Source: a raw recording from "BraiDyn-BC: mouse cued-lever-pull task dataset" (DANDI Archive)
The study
The collection pairs wide-field calcium imaging of mouse neocortex with behavioural measurements while 25 water-restricted, head-fixed mice train for 15 sessions to pull a lever with the right forelimb within 1 s of a tone and hold it for water.

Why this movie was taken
It is one excerpt of many, not chosen for what it shows and possibly uneventful. Awake female mouse VG1-GC#73 (VGluT1-Cre::Ai162, 116 days old), training day 2. GCaMP6s in excitatory neurons reports population calcium, not single cells, through the intact skull. Olfactory bulbs top, visual cortex bottom, left hemisphere left. Left panel: blue-excited fluorescence, fixed contrast, motion-corrected. Right panel: blue minus violet dF/F, against each pixel's 25th percentile in this clip, -5.3% (black) to +31.3% (white); some blood-flow signal can remain on vessels. The clip covers 0 to 59.4 s in 199 frames, about 0.3 s apart, each averaging 9 raw frames, so faster changes are blurred. Spatial scale not recorded. Tones (0.2 s), all without a pull in time or water: 3.9, 8.0, 12.5, 16.8, 21.3, 25.4, 29.6, 34.2, 39.2, 43.2, 47.9, 52.2, 56.5 s. No lever pull was detected; brief lick contacts occurred throughout, the longest at 3.6-4.2, 8.1-8.9 and 21.5-22.5 s.

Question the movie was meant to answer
Does activity across dorsal cortex change over the clip, where, and does any change relate to tones, licking or body movement?

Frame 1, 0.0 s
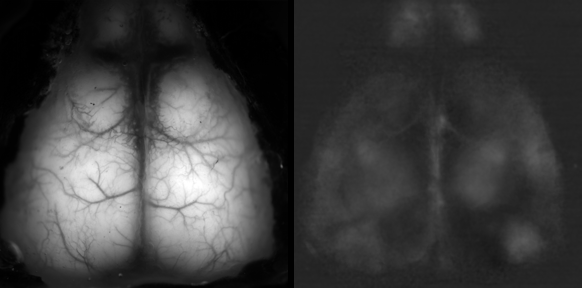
The dorsal neocortex of an awake mouse is at a low to moderate level of patchy activity, 3.9 s before the first tone. Its excitatory neurons express GCaMP6s, so each pixel pools calcium from many cell bodies and their processes, and the slow indicator stretches brief spiking over a second or so. The map runs from olfactory bulbs through frontal motor areas and the somatosensory body map to visual cortex, with retrosplenial cortex along the posterior midline. These areas are linked by thalamic, corticocortical and callosal connections, and in other awake mice licking, whisking and limb movement drive much of their shared activity. The clip asks whether tones, licks or movement shift this pattern in an animal barely trained to pull.

Right now, modest signal occupies both olfactory bulbs, paired patches in central cortex, probably limb and trunk somatosensory areas, and the lateral right cortex. The most distinct neocortical focus lies in right posterior cortex, probably visual, with a weaker, more diffuse counterpart on the left. Frontal motor cortex is near its baseline. The streak along the midline and its branches follows the sagittal sinus and veins, so it may be residual blood-flow signal rather than neuronal activity. One frame cannot reveal what drives these patches.

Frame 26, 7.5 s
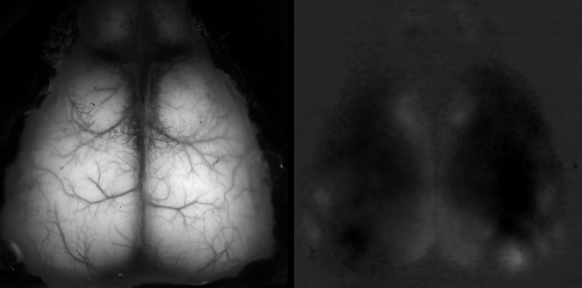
The neocortex cycles through bilateral activity states within seconds, and a limb-centred state follows each lick so far. Just after a brief lick contact at 0.2 s, presumed limb and lateral somatosensory areas rise (0.3-0.6 s). Visual areas then fall below baseline by 1.2 s. At 2.1-2.7 s, before any tone, calcium is up in visual cortex (strongest on the left, about 20%), retrosplenial, frontal motor and lateral somatosensory areas, with limb areas last to join. By 3.6 s, as a long lick begins, the signal favours frontal and lateral cortex, probably including orofacial and whisker areas. Limb and lateral areas stay up to 4.8 s, after the 3.9 s tone, while medial frontal cortex falls; at 6.3 s frontal and retrosplenial cortex rise again, and by 7.5 s most cortex is quiet except small medial frontal patches and the right visual focus.

Near mirror symmetry suggests shared thalamic, callosal or neuromodulatory drive. Licking, with its body movement and sensory feedback, could supply the limb pattern, whereas the visual and frontal rise at 2.1 s has no lick or tone beside it. The olfactory bulbs peak at 0.6 and 5.1 s, shortly after each lick begins, perhaps with sniffing. The midline streak fades as neighbouring cortex rises, which favours the vascular reading.

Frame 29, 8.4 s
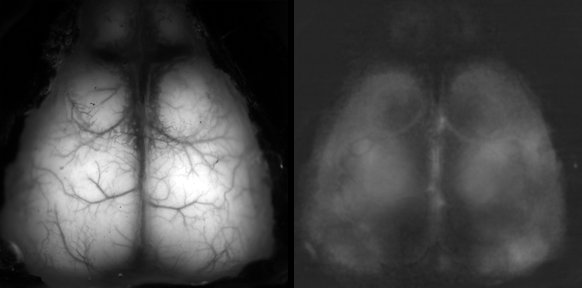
The cortex swings from its quiet trough into a broad bilateral rise around the second tone (8.0 s) and the long lick that starts at 8.1 s. Recovery is already under way at 7.8 s, with medial frontal patches broadening and lateral somatosensory cortex lifting, so the tone probably did not start it, although 0.3 s averaging blurs the order. Calcium is widespread by 8.1 s. By 8.4 s it concentrates in presumed limb and trunk somatosensory areas and lateral cortex, plus right visual cortex, while retrosplenial and parts of medial frontal cortex lag and the olfactory bulbs rise slightly.

This resembles the post-tone pattern at 5.1 s. A shared body-movement or arousal state, with sensory feedback from licking, could explain both, but tone and lick overlap here.

The sinus and its veins brighten abruptly as somatosensory cortex rises, so the inverse relation I noted earlier does not hold. Their vessel shape still favours a blood-flow or motion residue.

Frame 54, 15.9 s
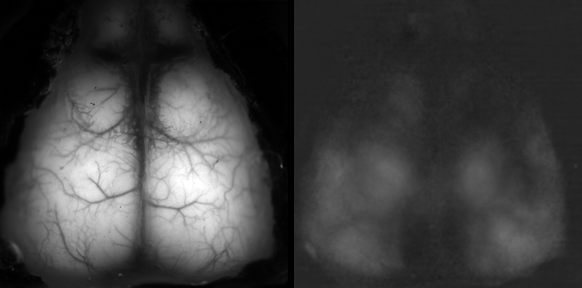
The cortex alternates between two roughly mirror-symmetric patterns, one tied to licking and one not. After the broad rise, frontal and lateral somatosensory cortex fall below baseline by 9.6 s. At 10.8 s medial frontal cortex is up while presumed limb areas are low. Frontolateral and lateral cortex then rise to about 12% at 11.4-11.7 s, with a lick contact at 11.5 s, and by 12.0 s limb and lateral somatosensory cortex and right visual cortex dominate. At 13.5 s, 1 s after the third tone, visual cortex is strongly active on both sides with medial frontal cortex, while somatosensory cortex is suppressed. Activity then spreads into retrosplenial cortex (14.7 s) before returning to limb and visual areas at 15.9 s, as another lick contact begins.

Limb activity at 12.0 and 15.9 s precedes the next tones but accompanies licks, and the 12.5 s tone, without a lick, is followed by no limb state. This weakens the tone explanation and favours licking. The load sensor agrees: movement is highest at 8-10 s (1.0) and low during the visual state (0.2-0.3 at 12-16 s), which therefore needs another drive, perhaps arousal or internal dynamics.

The olfactory bulbs peak at 9.3 and 12.3 s, about 1 s after each lick begins, and dip at 14.7 s without one, so lick-coupled sniffing could explain why they outlast the cortical rise. The sinus signal reverses to dark by 13.5 s, consistent with a vascular residue.

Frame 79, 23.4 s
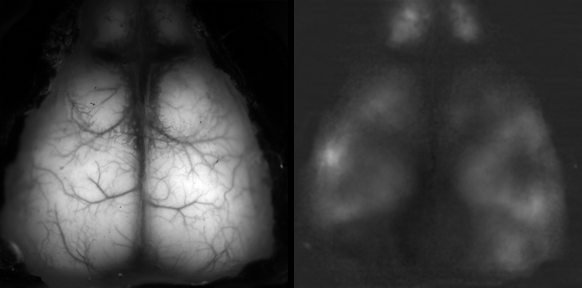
Cortex enters its strongest somatosensory and frontolateral state so far during the long lick (21.5-22.5 s). First, a limb state peaks at 16.2-16.5 s after the lick contact at 15.9-16.1 s. Visual cortex is already dropping at 16.8 s, as the next tone sounds, and by 17.7-18.0 s nearly all cortex is low on both sides; at 18.3 s the low persists mainly in right lateral cortex. Excitatory calcium then climbs from about 19.8 s in presumed limb, right posterolateral and visual areas, well before the 21.3 s tone. By 22.2 s it concentrates in limb (about 17%) and probably orofacial areas with lateral frontal cortex, while medial frontal and retrosplenial cortex are low. At 23.4 s, after the lick, this fades to a left lateral focus and a right ring around a quieter, possibly whisker, area.

The pattern resembles those around the earlier licks, whereas the 16.8 s tone, without a lick of its own, was followed by a general low. This favours licking or accompanying body movement over sound, with the early rise perhaps reflecting preparation or arousal. The olfactory bulbs peak at 23.1 s, about 1.6 s after the lick begins, perhaps with sniffing.

The 18.3 s state is clearly asymmetric, so near mirror symmetry is not constant. Midline veins brighten again around 21.9 s, consistent with blood-flow or motion residue.

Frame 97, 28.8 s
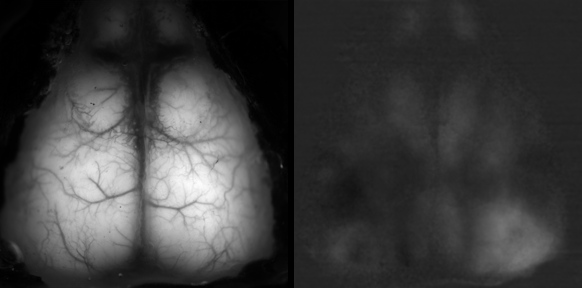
Cortex keeps cycling between a midline-dominated state and a lateral somatosensory one, now with only brief licks. After the lick-related activity, excitatory calcium collapses by 24.3 s, below baseline in visual cortex and deepest on the right. Frontal cortex then jumps from near baseline to more than 10% within one 0.3 s step at 24.9 s, strongest medially and joined by retrosplenial cortex. This is 0.5 s before the 25.4 s tone and its coincident lick contact, so neither started it. The signal falls again by 26.1 s except in right visual and a few lateral patches, without a clear limb state. Medial frontal and retrosplenial cortex rise together at 27.0 s while frontolateral cortex is suppressed. At 27.6 s, during another lick contact (27.4-27.6 s), activity rises broadly to about 9-11% laterally; by 27.9 s it favours frontolateral and presumed limb areas, and by 28.8 s right visual cortex dominates.

The 27.6-27.9 s pattern shows that a long lick is not required, only a brief contact, while 25.4 s shows that a contact does not always bring a limb state. Visual suppression at 24.3 s, before any new tone, fits poorly with sound as the cause of the similar drop at 17 s. The olfactory bulbs rise again around 26.1 s, soon after the 25.4 s contact, as cortex falls, perhaps with sniffing.

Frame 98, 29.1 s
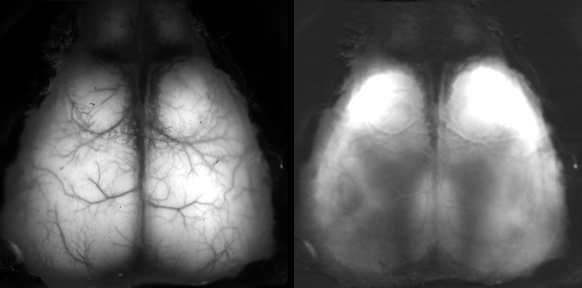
Frontal cortex on both sides fires a sudden, massive discharge, by far the largest event yet. Within one 0.3 s step, excitatory calcium in frontolateral, probably secondary motor and orofacial motor, areas goes from near baseline to beyond the +31% display limit, somewhat more extensively on the right. A weaker rise covers the lateral margins, retrosplenial and visual cortex, while presumed limb areas next to the midline rise least. The olfactory bulbs hardly change, so this is not a uniform illumination change; thin bright lines along vessels are probably blood-flow or motion residue.

The next tone is still 0.5 s away, so it cannot be the cause. The step is more than twice the frontal jump at 24.9 s. The brain image, including tissue outside cortex, makes its largest residual shift so far in the same step, about ten times the usual one, which suggests a brisk head or body movement. A vigorous movement, perhaps leading into a lick, is therefore a good candidate. An interictal-like discharge remains an alternative: in some GCaMP6 lines large, bilateral anterolateral events occur, but they recur faster than 0.1 Hz and were rare or absent in the VGluT1-Cre lines surveyed, which did not include Ai162 (PMC5604087). Whether it recurs in the same form will help tell these apart.

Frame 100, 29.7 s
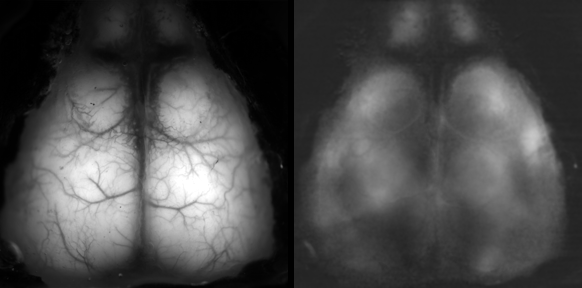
The frontal discharge decays over about a second, as expected when a brief synchronous burst is reported by a slow indicator. At 29.4 s frontolateral calcium is still 25-30%, among the highest values yet seen, and at 29.7 s about 14-19%, with right lateral, probably orofacial somatosensory, cortex at about 21%. GCaMP6s outlasts the spikes it reports, so this decay fits a single short volley but cannot time it, and clipping hides the true peak. The brevity therefore does not separate an interictal-like event from a brisk twitch or the onset of licking. A lick contact begins at 29.7 s and the brain image is still settling back from its shift, which favours movement.

In the wake of the burst, presumed limb and trunk areas stay raised on both sides while retrosplenial and most visual cortex falls, leaving a small right visual focus. This resembles the earlier lick-related somatosensory state, so ordinary cycling apparently resumes, perhaps with sensory feedback from movement. The olfactory bulbs climb steadily. Limb and bulb rises are under way at 29.4 s, before the 29.6 s tone, so the tone probably did not start them.

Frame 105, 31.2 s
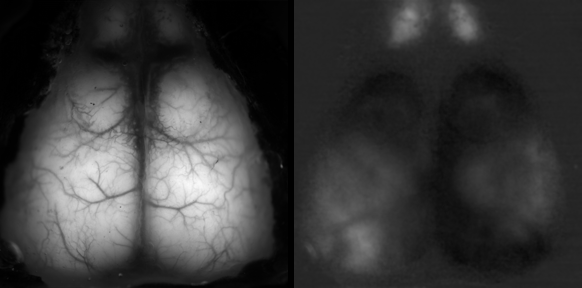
Cortical activity drains from front to back after a lick contact, leaving frontal cortex below baseline about 2 s after its discharge. Excitatory calcium in presumed limb areas strengthens to 13-15% at 30.0 s, during or just after the contact at 29.7-29.9 s, while the right orofacial focus starts to fall. By 30.6 s a limb and posterolateral arc surrounds a quieter, probably whisker, area on each side, much like the state after the 21.5 s lick. Calcium then shifts backward on the left into a visual focus by 31.2 s, while right visual and retrosplenial cortex are suppressed, the opposite of the 28.8 s asymmetry.

The frontal low could be inhibition or adaptation after the burst, but it also occurred at 9.6 s without one, so it does not favour an interictal-like event over movement. Incompletely corrected blood inflow could deepen it. The discharge has not recurred.

The olfactory bulbs reach about 12% at 30.9 s, 1.2 s after the lick begins, as cortex falls. Their delay matches earlier licks, so lick-coupled sniffing could explain the mismatch. The limb rise began before the 29.6 s tone, though licking, sound or both could have added to its peak.

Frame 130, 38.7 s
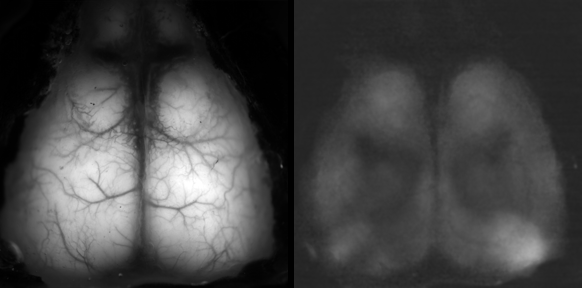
Cortex falls into its deepest frontolateral and lateral somatosensory low, then produces two abrupt frontal rises with a lick-related limb state between them. At 32.1-32.4 s, 3 s after the discharge, both sides reach the display floor while visual cortex recovers first. Inhibition or adaptation after the burst, or incompletely corrected blood inflow, could contribute, but the low extends behind the burst's main frontal territory, so a brain-state change is equally plausible. By 33.6 s posterolateral and visual cortex are active on both sides.

Frontolateral cortex jumps to about 11% at 33.9 s, before the 34.2 s tone, while limb areas stay low; it peaks at 34.2 s and is already nearly gone by 34.8 s. That tone, with no lick contact, is followed by little limb activity. Retrosplenial and medial frontal cortex lead at 35.4-36.0 s. After a lick contact at 36.4 s, presumed limb and lateral areas dominate (36.6-36.9 s) and the olfactory bulbs rise, as after earlier licks. Following a quiet spell, frontolateral cortex leaps within one 0.3 s step to 15-18% at 38.4 s, with limb areas spared; at 38.7 s it is halved and right visual cortex peaks.

Neither frontal rise needs sound. The 38.4 s event repeats much of the 29.1 s pattern at roughly half the size, so this network can be recruited abruptly in graded amounts, which weakens an all-or-none interictal-like reading. Its driver, perhaps a whisker, face or body movement, is not shown.

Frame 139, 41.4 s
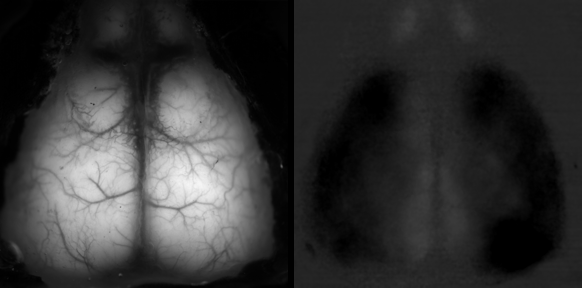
Cortex runs through a whole cycle in under 3 s, ending in another deep lateral low. The frontal and right visual activity is already fading at 39.0 s. Frontal cortex starts to rise again at 39.3 s, about when the 39.2 s tone sounds, and a diffuse bilateral rise follows by 39.6 s, with a lick contact at 39.6-39.7 s. Presumed limb areas peak at 39.9 s (13-14%), and by 40.2 s activity has narrowed to limb and lateral somatosensory areas while medial frontal, retrosplenial and visual cortex fall. The rise follows the tone here, but the lick contact follows it too, so sound may act by prompting licking or movement; coincidence with spontaneous cycling remains possible.

Retrosplenial cortex takes over by 40.8 s as right visual cortex drops. By 41.4 s frontolateral, lateral and right visual areas reach the display floor, probably from reduced excitatory drive, perhaps exaggerated by residual blood signal. No event of the 29.1 s size precedes it, so the similar 32.4 s low need not have been a burst aftermath.

The olfactory bulbs peak around 40.5 s, about 0.9 s after the lick contact, then fade as cortex falls, the same delayed relation to licking as before.

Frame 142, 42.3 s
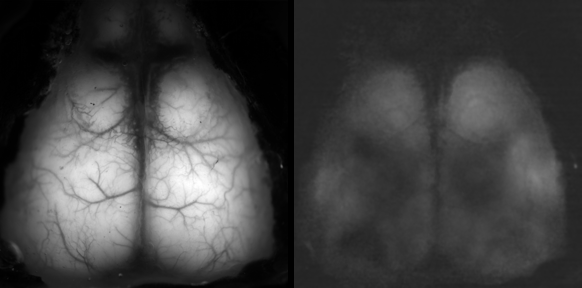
Cortex flips from the lateral low into a bilateral frontal state within about 0.6 s, and recovery starts at the back. Visual cortex returns to about baseline by 41.7 s while frontolateral and lateral areas are still low. By 42.0 s excitatory calcium has jumped in frontal motor cortex on both sides and in right lateral, probably whisker or orofacial, cortex. Presumed limb and trunk areas dip to a local low as this happens, then partly refill by 42.3 s, when the lateral foci strengthen, more on the right.

The next tone is 0.9 s away and no long lick is logged, so self-generated movement, perhaps of whiskers or face, or arousal is more likely.

The frontal territory and relative sparing of limb areas recall the 29.1 s discharge, but this rise is much weaker and holds for at least 0.3 s. Ordinary activity can therefore recruit this network abruptly, so suddenness alone is weaker evidence for an interictal-like event. The olfactory bulbs fade to baseline as frontal cortex rises.

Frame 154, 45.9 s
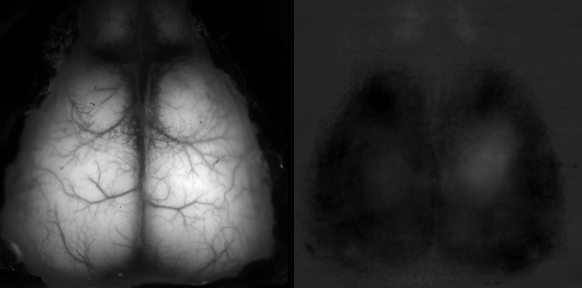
Cortex repeats a now familiar sequence: a broad rise, a limb-centred state around a lick, brief visual activity, then a deep low. Excitatory calcium spreads from frontal cortex into posterolateral and visual foci on both sides by 42.6-42.9 s, before the 43.2 s tone, so sound did not start it. By 43.5 s nearly all dorsal cortex is up, during a lick contact at 43.3-43.6 s. Tone and lick could each have added to this, and the sinus also brightens, as at 8.4 and 21.9 s, suggesting movement or blood-flow residue.

By 44.1 s medial frontal and retrosplenial cortex drop, while presumed limb areas and a lateral arc persist around a quieter, probably whisker, area. The limb foci remain strong at 44.7 s as the olfactory bulbs peak, again about 1.4 s after a lick begins, which fits sniffing coupled to licking or body movement.

Visual patches, larger on the right, outlast most activity at 45.3 s. By 45.9 s most cortex is far below baseline except a right limb or trunk focus. This low follows no large discharge, further weakening a burst-specific explanation for the 32.4 s low.

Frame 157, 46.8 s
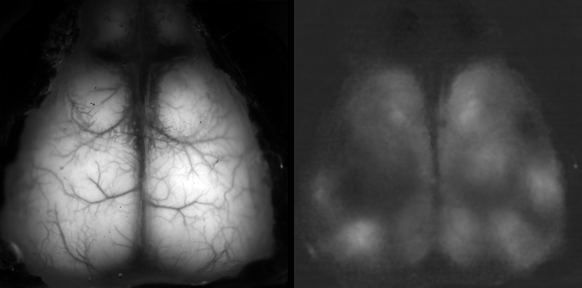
Cortex rebounds from the deep low into a distributed state of frontal, visual and lateral activity, with somatosensory cortex lagging. By 46.2 s excitatory calcium has jumped in frontal motor cortex, more on the right, and in right retrosplenial and medial visual areas. Left somatosensory cortex stays low and the right limb or trunk focus gives way. The rise is broader by 46.5 s. By 46.8 s it has sharpened into paired medial frontal foci, a strong left visual focus with a more diffuse right counterpart, and far lateral foci, stronger on the right and possibly auditory or secondary somatosensory.

The last tone was 3.6 s ago and the next is 1.1 s away, so even a possible auditory focus is not tone-evoked here. Spontaneous movement or an arousal shift is more likely, perhaps with release from the preceding low. The multifocal build-up over 0.9 s, at lower amplitude, does not repeat the 29.1 s discharge. The olfactory bulbs dim as cortex rises, as at 42.3 s.

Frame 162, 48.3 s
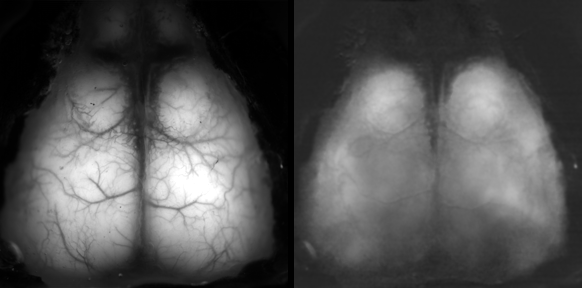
Activity moves forward and outward: cortex turns the multifocal state into a sustained bilateral frontal and lateral rise as visual cortex disengages. The left visual focus holds through 47.1 s while its right counterpart fades, and lateral somatosensory cortex fills in on both sides by 47.4 s. By 47.7 s excitatory calcium covers most of dorsal cortex, and the left visual focus is dissolving. Frontolateral motor cortex keeps climbing to about 21% at 48.3 s, while the medial foci level off and retrosplenial and visual cortex fall, leaving an abrupt edge behind right posterolateral cortex.

The spread is visible by 47.4 s, so the 47.9 s tone did not start it, though sound could have boosted the later frontal peak. A lick contact begins at 48.3 s, as frontolateral cortex peaks, so preparation for licking or movement is a plausible drive, alongside rising arousal. The territory again resembles the 29.1 s discharge, but this rise builds over about 1 s and stays within the display range, so it looks like ordinary recruitment. The olfactory bulbs stay low; sharper vessel outlines suggest some blood-flow or motion residue.

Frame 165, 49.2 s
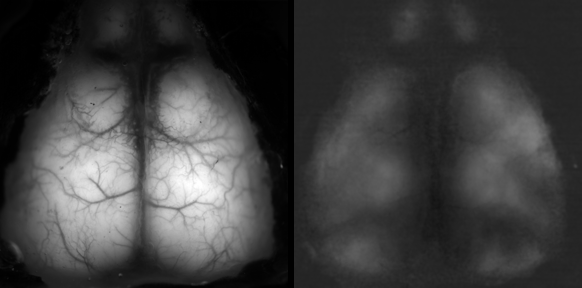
Cortex moves from the frontal peak into a limb-centred state around a lick contact (48.3-48.5 s), then drains from the midline outward. By 48.6 s excitatory calcium rises in presumed limb and trunk areas on both sides and returns to lateral visual cortex, so the visual disengagement I described was brief. Medial frontal cortex is already falling and, by 48.9 s, is low along with retrosplenial cortex. By 49.2 s the limb, anterolateral and visual patches are fading, and the right lateral, probably orofacial, focus is strongest. The olfactory bulbs climb throughout, perhaps with sniffing.

The last three tones (39.2, 43.2, 47.9 s) were each followed by a lick contact within 0.1-0.4 s and by this limb state and raised bulb signal soon after. The limb state therefore seems to travel with the lick: sound could prompt or time licking, but the cortical rise began before two of these tones, so the mouse may also be anticipating them, and limb states followed licks without a tone at 11.5 and 36.4 s.

Frontal activity falls to about half within 0.6 s of its peak and to a tenth by 1.2 s, much as after the 29.1 s discharge, so the decay does not set that event apart; its one-step onset and size do. The sinus stays bright at 48.6 s, probably a blood-flow or motion residue.

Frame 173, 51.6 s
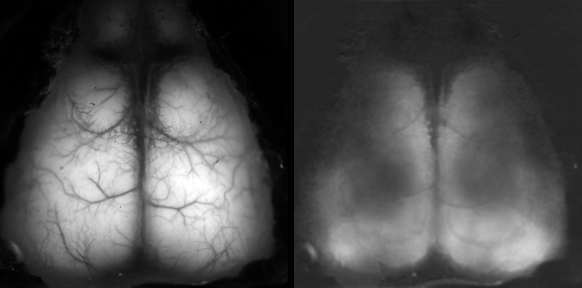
Cortex empties, then switches into its strongest midline and visual state so far, with the somatosensory body map left relatively low. The limb-centred activity decays by 50.1 s, right visual cortex dips at 49.8 s, and lateral cortex on both sides is modestly below baseline by 50.4 s. At 50.7 s, with right visual cortex still suppressed, faint medial frontal and retrosplenial signal appears along with a small left somatosensory focus. By 51.3 s excitatory calcium is high in visual, retrosplenial and medial frontal cortex on both sides; by 51.6 s visual cortex climbs further, to about 24% on the right, while presumed limb and trunk areas remain a relative low.

Retrosplenial cortex is reciprocally connected with sensory cortex in rodents (PMC7438634), so these areas may recruit one another, perhaps with a shared thalamic or arousal drive. The last tone was 3.4 s ago, the next is 0.6 s away, and no lick contact occurs in this stretch, so none readily explains it. The load sensor averages only 0.2 for 50-52 s, so strong body movement is unlikely to be the drive either. The pattern resembles 13.5 s, also a low-movement moment, including the dark sinus, but not the frontolateral 29.1 s discharge. The olfactory bulbs fall below baseline as cortex rises.

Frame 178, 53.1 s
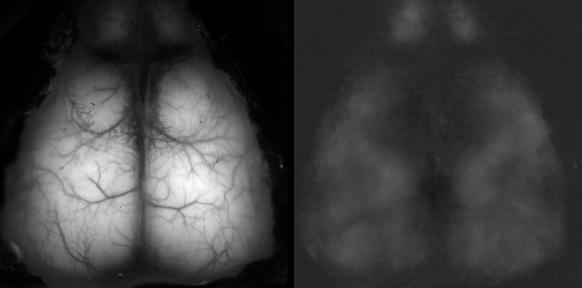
Cortex holds its midline and visual state until the tone, then passes through a broad, still posterior-weighted rise and drains into a weak limb-centred pattern around a lick. Presumed limb and trunk areas are already filling in at 51.9 s, before the 52.2 s tone, while left and right visual cortex stay strong. At 52.5 s, as a lick contact begins (52.4-52.7 s), calcium is raised across both hemispheres, about 20% in visual cortex, 13-14% in limb areas and 8% in frontolateral cortex. By 52.8 s it is falling in most areas; medial frontal and retrosplenial cortex sit near baseline by 53.1 s. The limb areas and lateral arcs stand out then because they decline less, not because they surge.

The olfactory bulbs recover from their dip by 52.5 s and are clearly up by 52.8 s, perhaps with sniffing. This is the fourth consecutive tone followed within 0.4 s by a lick contact and then by a limb pattern and bulb rise, which suggests that sound, or its expected timing, prompts licking and that licking carries the limb state. The early limb filling shows that sound did not start the sequence, and the 12.5, 16.8 and 34.2 s tones, without such a lick, were not followed by one. The sinus stays bright at 52.8 s, again probably a blood-flow or motion residue.

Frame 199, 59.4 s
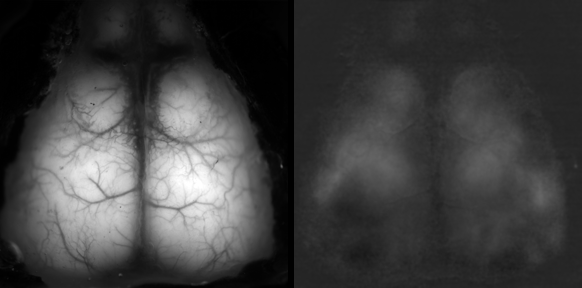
The clip ends as it began: cortex keeps switching between frontal, somatosensory, visual and midline states. By 54.0 s frontal and lateral cortex are low while visual cortex stays moderately raised. At 54.6 s visual and retrosplenial cortex surge within one step to about 15-18% on both sides, with no tone or lick; by 55.2 s this has faded and presumed limb areas are the main low. Frontolateral cortex jumps to about 10% at 55.8 s with limb areas still low. A lick contact follows at 56.2 s, and limb, lateral and frontolateral areas are high by 56.4 s, at or just before the 56.5 s tone. By 57.3 s visual cortex has collapsed, to the display floor on the right, with bulb signal raised. Medial frontal and retrosplenial cortex then dominate at 58.2 s, and limb and frontal areas rise weakly by 59.4 s.

Here the limb state follows a lick that precedes the tone, which favours licking over sound as its companion; the frontolateral rise just before it could reflect preparation. The weak limb rise at 59.4 s has no logged lick, so the link is not absolute. The 54.6 s visual surge occurs while the load sensor reads low (0.2 for 54-56 s), pointing away from strong body movement as its drive. The 29.1 s discharge has not recurred at its full size, so its origin stays unresolved, though the smaller frontal jumps at 38.4, 42.0 and 55.8 s make a behavioural origin likelier.

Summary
Excitatory neurons across dorsal cortex, linked by thalamic, corticocortical and callosal connections, pass through recurring, largely bilateral activity states, which GCaMP6s reports as pooled calcium. Cortex alternates among limb and lateral somatosensory states (12.0, 22.2, 44.1 s), frontal or frontolateral states (38.4, 42.0, 48.3 s), visual and midline states (13.5, 51.6, 54.6 s) and widespread lows (18.0, 32.1, 41.4, 45.9 s). Most transitions take 0.3 to 2 s. Symmetry is incomplete: right lateral cortex is selectively low at 18.3 s, and one visual cortex at times exceeds the other.

One event stands apart in size. At 29.1 s frontolateral cortex on both sides exceeds the display limit within one frame step, then decays over about 1 s. Smaller frontal jumps share its pattern (33.9, 38.4, 42.0 s). Limb-centred states cluster after licks, often after a frontal rise, and the olfactory bulbs peak about a second after licks begin. Movement and licking are the likeliest companions of the limb states; visual and midline states arise without them.

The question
Yes, activity changes across nearly all dorsal cortex (28.8, 38.7, 48.3 and 59.4 s show four different patterns), and part of the change relates to licking and movement.

Licking: of 15 limb-dominant peaks, 14 came 0.3-1.4 s after a lick contact began, windows that fill about a third of the clip. Only the 25.4 s contact lacked one, and only the weak 59.4 s rise lacked a lick.

Body movement: load-sensor averages over 2 s rise with limb and lateral activity (rank correlation about 0.7-0.8) and with the bulbs (0.6), not with visual cortex (about 0), and fall slightly with retrosplenial activity (-0.4). Which body part moved is unknown.

Tones: eight of 13 were followed by a lick contact within 0.5 s, against about 1.6 expected by chance. Tones without such a lick (12.5, 16.8, 34.2 s) brought no new limb state, and in another session of this mouse 12 lick-free tones drew almost none while its two licks did. Cortex often rises before the tone (7.8, 21.0, 42.9, 51.9 s), perhaps anticipating it. Sound therefore probably acts largely by prompting or timing licks. All of this is correlation, and licking cannot be separated from accompanying movement or arousal.

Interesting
1. The 29.1 s frontal discharge coincides with the largest shift of the brain image, and a lick contact follows 0.6 s later. Smaller jumps share its pattern, it decays like the 48.3 s rise, and a similar 20% frontal jump accompanies a lever pull in another session of this mouse, so a brisk movement is likeliest. Interictal-like events in other GCaMP6 lines recur faster than 0.1 Hz (PMC5604087); here there was one in a minute. Its size leaves that alternative open. Test: examine unaveraged frames, longer recordings and synchronized video, with local field potentials.

2. The olfactory bulbs seem to follow their own course, but 15 of their 16 peaks fall 0.4-1.6 s after a lick contact begins, outlasting the cortical rise. Sniffing coupled to licking could drive this; I am fairly confident of the timing, less so of sniffing. Test: record respiration and cross-correlate it with bulb and cortical calcium.

3. Visual and midline states (13.5, 51.6, 54.6 s) are among the strongest yet occur without licks and with little movement. Arousal, eye movements or internal dynamics could drive them. Confidence in the dissociation is moderate, in any cause low. Test: record pupil and eye position, and repeat in darkness.

